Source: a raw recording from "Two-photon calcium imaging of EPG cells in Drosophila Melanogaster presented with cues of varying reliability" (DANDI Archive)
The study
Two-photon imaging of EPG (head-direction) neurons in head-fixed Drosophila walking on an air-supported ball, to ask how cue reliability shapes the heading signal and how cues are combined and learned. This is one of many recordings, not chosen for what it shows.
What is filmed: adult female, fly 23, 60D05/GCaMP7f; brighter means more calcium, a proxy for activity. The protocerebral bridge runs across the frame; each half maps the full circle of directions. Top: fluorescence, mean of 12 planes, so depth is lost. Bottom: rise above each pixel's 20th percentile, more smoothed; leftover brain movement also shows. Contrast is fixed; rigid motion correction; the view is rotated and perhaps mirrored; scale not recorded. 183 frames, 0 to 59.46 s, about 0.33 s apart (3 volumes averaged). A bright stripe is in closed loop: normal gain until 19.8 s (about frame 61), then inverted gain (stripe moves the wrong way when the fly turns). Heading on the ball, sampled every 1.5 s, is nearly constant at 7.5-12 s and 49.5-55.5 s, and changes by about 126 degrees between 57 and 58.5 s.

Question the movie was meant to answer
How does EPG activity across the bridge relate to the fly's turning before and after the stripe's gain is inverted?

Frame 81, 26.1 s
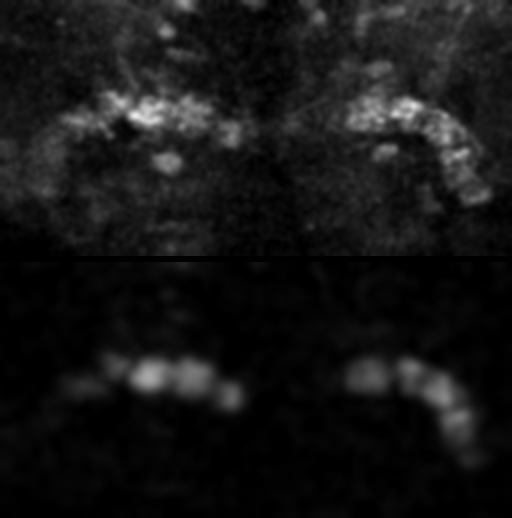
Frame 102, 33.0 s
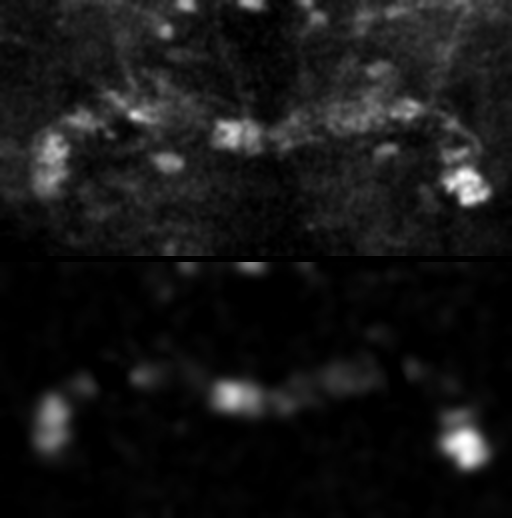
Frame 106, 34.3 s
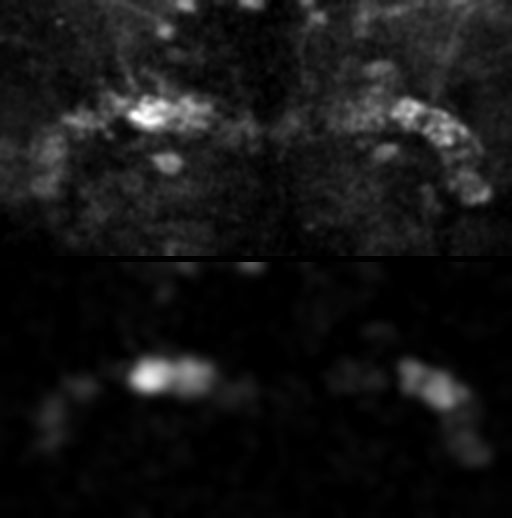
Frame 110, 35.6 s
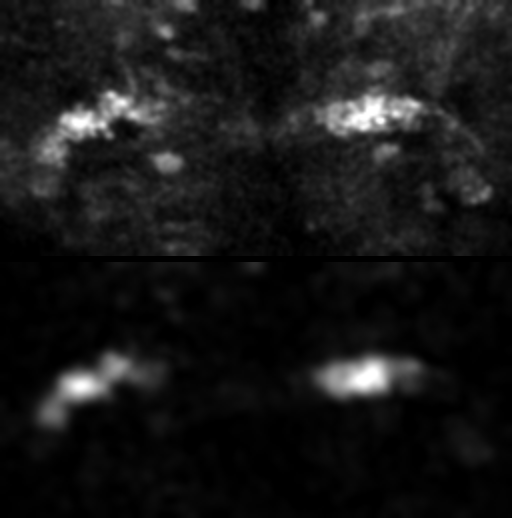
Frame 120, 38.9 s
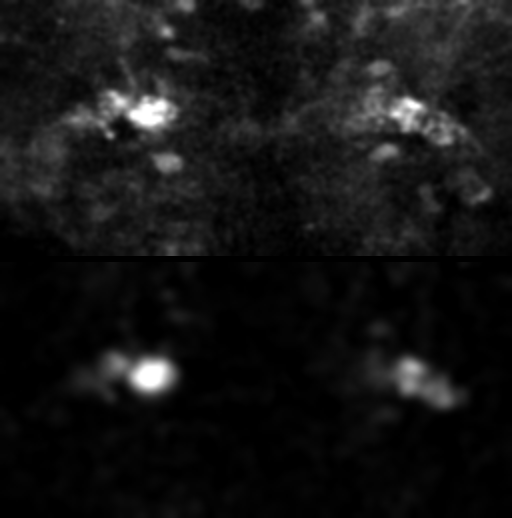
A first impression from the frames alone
The bump keeps nearly the same absolute heading-to-glomerulus map for about 30 s, apart from one excursion. The notes judged turns step by step and called the link mixed after 43 s. The heading values in the notes give another picture. At about 145 (25.5 s), 132 (31.5 s), 129 (34.5 s), 142-145 (39-40.5 s), 150 (48 s) and 146 degrees (57 s), the bump is centred on or near the same mid-bridge glomerulus of the first half, with a matching copy in the second. At 51-108 degrees (36-37.5 and 49.5-55.5 s) it sits further out in the first half. At 182-196 degrees (27 and 33 s) it sits toward the midline. The main exception is 44-46.5 s. The bump therefore returns to a remembered location after each turn rather than drifting, as expected from an anchor. The fit is imperfect: the bump lies further out at 108 than at 51 degrees. The positions are seen in the frames; the heading values are chained from the notes' differences; the anchoring is inference. A favoured resting glomerulus could also contribute.

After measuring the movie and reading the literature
Fly compass follows the reversed stripe, then jumps
In one fly, for about 20 seconds after a stripe was set to move the wrong way, compass activity shifted in the opposite direction to its earlier response to turning, as expected if it followed the stripe, and then it jumped to a new alignment.

EPG neurons carry one activity bump per half of the bridge. In normal closed loop the fly's turning and the stripe push it the same way; inverted gain sets them against each other. The file has no stripe trace, so which one the bump follows must be inferred from its sign relative to heading.

The first reader was right that there is a tight map. At 21-43.5 s phase minus heading has R=0.96, a 17-degree spread and slope 1.01. Controls given the same freedom to choose window and lag reach at most 0.83, and an offset fixed on the first half predicts the second within 19 degrees. Both halves agree, and neither mask, normalisation, extra averaging nor removal of blurred frames changes it. A favoured resting glomerulus does not explain it.

Two parts of the reading fail. First, this is not a heading map carried through inversion. At 0-18 s the opposite combination is stable (R=0.91) and 4 of 4 large turns moved the bump the other way. The simplest account is that the bump follows the stripe, which now moves backwards; no memory is needed. The timing is a real weakness: the sign change fits best at 13.5-16.5 s and anywhere from 13.5 to 19.5 s nearly as well, before the stated 19.8 s switch, and continuity of the stripe offset is undecided. Causation by the switch is therefore not shown.

Second, the map lasts about 20 s, not 30. The bump departs at 44-46.5 s, and afterwards misses the earlier offset by 33-80 degrees. Over the reader's window the spread is 47 degrees. The cause of this single break is unknown.

Counting the main movie, 2 of 3 flies in normal-to-inverted clips show the reversed relation early. Fly 24 does (0.93 vs 0.59 at 21-40 s), though less clearly over its whole block (0.87 vs 0.74); fly 28 does the opposite (0.31 vs 0.86). Late in the inverted block 3 of 3 other flies favour true heading by vector strength, but in one the individual turns disagree; after return to normal gain 2 of 3 favour it and one is undecided.

The source paper, opened, reports this: some flies' bumps track the cue so that a right turn registers as a left turn, and learners show unpredictable early dynamics. Its remapping index is the difference of the same two vector strengths. The finding is real in shortened form, ordinary for this experiment and already explained. Only the abrupt change near 44 s is not in the text I read, and it is one event in one fly.

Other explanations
1. Remembered location of the earlier heading map, as the finder implies (0.05). For: tight phi-h. Against: sign opposite to 0-18 s; a visible stripe makes memory unnecessary; the offset does not return after 44 s.

2. Favoured resting glomerulus as the full account (0.04). For: phi alone is concentrated (R 0.74) and so is heading (0.79). Against: R- 0.96 exceeds every selection-matched control (0.83), slope 1.01 across 150 deg, held-out error 19 deg.

3. A sign change that began before, and independently of, the gain switch, or a clock offset between imaging and stimulus (0.1). For: change point 13.5-19.5 s, R- 0.96 at 15-19.5 s. Against: only four samples and one large turn there. Cannot be separated without the stimulus record.

4. Tracking, brain motion, projection or averaging (below 0.02). Depth projection cannot reverse sign between two 20 s stretches of the same file. Three-volume averaging smears fast moves, but dropping low-strength samples gives R- 0.96-0.95 and averaging three more frames gives 0.96. Residual shift at most 0.6 px.

5. Heading aliasing at 1.5 s. Unlikely to make R 0.96; could make part of the 44-46.5 s jump. Not testable.

6. Early learning of the inversion as cause of the 44 s break (0.1). For: the bump moves the self-motion way at 43.5-45 and 57-58.5 s. Against: it moves back the other way at 46.5-48 s relative to that, R- is 0.83 vs R+ 0.72 from 48 s.

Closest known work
Nearest: PMC12321575 (opened, source paper). Same preparation and protocol (gain +1 for 200 s, -1 for 800 s); reports cue-following with reversed direction in some flies and unpredictable early dynamics in learners. Left over: only the timing within one fly's first 40 s, including one abrupt offset change.

PMC12724720 (opened, passages): stable bump-cue offset in closed loop, stored across darkness. Same cue anchoring; no inverted-gain test in the passages read.

PMC11365315 (opened, passages): ring-attractor model at low, normal and high gain; model only.

PMC5440168 (title and abstract only): angular-velocity integration in the heading circuit.

PMC4704792 (id tried from memory): not in the open collection, not used.

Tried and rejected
Offset continuity across the switch: rejected as a test, since the prediction depends on the exact switch time (main errors 36, -90, -126 deg for 18, 19.5, 21 s; other2 -3, -53, -21; other3 -38, -10, 154). Dating the sign flip: not precise in main (13.5-19.5 s), nor in other2 at 0.33 s lag (13.5-31.5 s). Stable phi+h after inversion in main: rejected for 21-43.5 s (R+ 0.34). The 30 s duration: rejected. My own earlier shifted-heading controls were not matched for window and lag choice; replaced by matched ones, which raise the null from 0.59 to 0.83. Broad-bump frames 101-103 and 149-151 as two competing bumps: not pursued, as averaging could smear a moving bump. Searches 16, 17, 21, 25, 29, 30 found no closer open paper.

